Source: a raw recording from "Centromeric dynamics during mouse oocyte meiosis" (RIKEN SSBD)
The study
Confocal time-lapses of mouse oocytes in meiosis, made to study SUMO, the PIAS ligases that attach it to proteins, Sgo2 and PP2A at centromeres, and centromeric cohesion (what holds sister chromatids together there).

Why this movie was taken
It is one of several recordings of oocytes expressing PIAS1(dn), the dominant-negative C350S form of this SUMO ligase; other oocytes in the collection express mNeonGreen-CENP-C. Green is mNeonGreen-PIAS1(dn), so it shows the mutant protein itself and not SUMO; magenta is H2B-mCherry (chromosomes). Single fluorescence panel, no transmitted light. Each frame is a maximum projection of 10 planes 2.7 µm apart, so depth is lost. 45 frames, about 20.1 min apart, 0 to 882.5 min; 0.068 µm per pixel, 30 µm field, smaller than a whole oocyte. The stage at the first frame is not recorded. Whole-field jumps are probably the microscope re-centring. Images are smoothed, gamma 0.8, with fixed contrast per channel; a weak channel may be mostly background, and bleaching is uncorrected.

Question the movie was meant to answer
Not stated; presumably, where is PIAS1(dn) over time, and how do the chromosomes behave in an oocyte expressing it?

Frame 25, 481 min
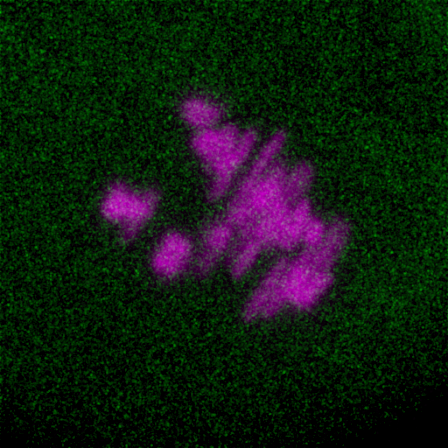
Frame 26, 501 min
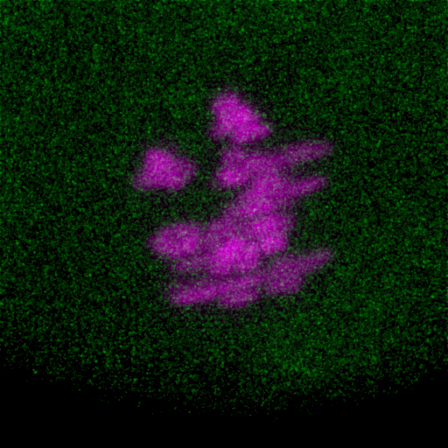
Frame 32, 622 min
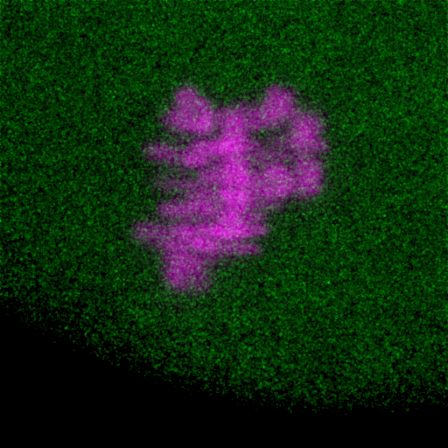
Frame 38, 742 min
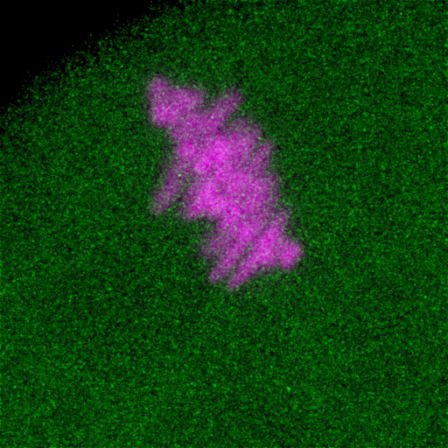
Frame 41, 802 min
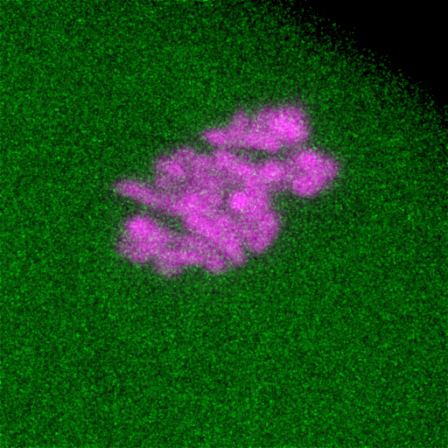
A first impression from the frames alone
The chromosome group and nearest cortex turn one way, through about a full circle, mostly after 602 min. Seen: the oocyte edge passes below, left of, above, right of and again below the chromosomes between 602 and 882 min, always clockwise, after about 45° of the same turn from 421 to 501 min. The bivalents' stretch axis turns the same way by roughly 330 to 340° over 602 to 882 min, so spindle and near cortex move together. The notes report pieces of this as a 'roll' but not one sustained, faster late turn. Inference: most of the motion is about the viewing axis, which alone would not tilt the plate, so tilt readings of the belt's opening need a separate out-of-plane turn. Causes could be whole-oocyte rotation inside the zona by flow or handling, cortical or cytoplasmic flow, or a spindle travelling round a still cortex while the microscope re-centres on it.

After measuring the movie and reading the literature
One undivided egg cell turned almost full circle
In one of six mouse egg-cell movies, the chromosomes and the nearby cell edge turned together, clockwise, through nearly a full circle in under five hours; whether the whole cell rolled or only its contents moved was not tested.

What cannot be tested comes first. This recording has no transmitted light, zona mark or stage log, and tracking the green cytoplasm failed even where the cell was still. So the movie cannot tell a rolling cell from a spindle orbiting inside a still one. What follows is one cell.

In this oocyte, which shows no anaphase in 882 min, stripes made by stretched bivalents mark the spindle axis. From 602 to 882 min they turn 338° clockwise, and the direction of the nearest cell edge turns 345°. Both average 73° per hour; all 14 steps of each are clockwise, and the angle between them stays at 246 ± 7°. A coarser refit gives the same totals. Shuffling the cortex steps more than doubles the spread (p = 0.004). Projection loses depth, but it cannot by itself move the cell edge round all four sides of the chromosomes.

Some measurements go against a simple rigid turn. The outline of the chromosome group lags the stripes, registering whole chromosome images gives smaller, ambiguous steps, and step-by-step agreement is weak (0.18) once the largest step is dropped. Tilt or skew must be changing too. The first reader's earlier '45° of the same turn' is a different event: at 421-521 min the stripes swing about 102° and the visible cortex about 33°, followed by a pause to 602 min.

The turn appears in 1 of 6 movies. With the same measure, net cortex turn in the five others is 5 to 60° over spans of 181 to 341 min. Four of those had divided or were dividing; only CENP-C oocyte L20 stayed undivided, and it moved about 60° net, not a circle. In L20 the spindle also turned 121° while the cortex turned 60°, so independent spindle movement is not special to PIAS1(dn). Three of three sister PIAS1(dn) movies lack the turn, but none is a late undivided match, so no effect of PIAS1(dn) is claimed or cleanly excluded.

My best inference, at about 70%, is that the whole oocyte rolled inside its zona while the microscope re-centred. The nearest paper, PMC8713988, reports zygotes and two-cell embryos pitching, rotating and probably rolling in a static zona. The orbiting rival also has a precedent: 10 of 35 spindles in PLK1-inhibited meiosis II oocytes spun round the periphery (PMC8448345). What is left as new is a single near-complete turn in an undivided oocyte. The source paper could not be found in PMC. The practical point is a caution: in this movie, angles read in image coordinates should be referred to the cortex.

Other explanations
1. Spindle orbiting under a still cortex, the microscope following: about 20%. For: 10 of 35 PLK1-inhibited meiosis II oocytes had spindles spinning around the periphery (PMC8448345); path 120-160 µm at 0.43-0.58 µm/min here. Against: it must hold one oblique angle to the cortex all the way round, with chromosomes 12-17 µm from the projected edge. Not excluded by any test.
2. Cytoplasm turning inside a still membrane and carrying the spindle: about 7%. Not separable here. Metaphase II streaming is described as near-stationary and bi-directional (PMC4966953).
3. File or instrument artefact (spliced, rotated, repeated frames): about 2%; motion is gradual and chromosomes remodel between frames.
4. Aliasing by a full turn per 20 min: about 1%.
PIAS1(dn) as cause: not supported; absent in 3 of 3 sister PIAS1(dn) movies, though those had divided, so this is not a matched test.

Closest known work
Nearest: PMC8713988 (passages opened): mouse zygotes and two-cell embryos pitch, rotate and probably roll inside a static zona. Same: whole-cell in-plane rotation with tilt. Differs: around first cleavage, tied to cell elongation. Left as new: a near-complete, one-direction turn in one undivided meiotic oocyte, as a single case.
PMC8448345 (passages opened): 10/35 PLK1-inhibited, activated meiosis II oocytes had a spindle spinning round the periphery. Same: spindle sweeps round the cell. Differs: after chromatid separation, under a drug.
PMC4966953 (passages opened): metaphase II streaming, bi-directional and nearly stationary; not a rotation.
PMC12894720 (searched inside): sperm-head rotation only; not relevant.

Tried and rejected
Registering whole chromosome images: ambiguous near 180° and pulled by the changing outline; not used for totals, but its smaller steps are reported as evidence against a rigid flat turn. Green-texture registration: no power. Free circle fits unstable with little background visible; replaced by bounded disc fits. Nearest-background direction in sister movies replaced by the same disc fit as in the main movie. 421-501 min as the first part of the same joint turn: rejected. PIAS1(dn) link: not supported. A polar body holding the cell still: the four divided oocytes turn little, but the undivided L20 does not circle either, so it stays a guess.

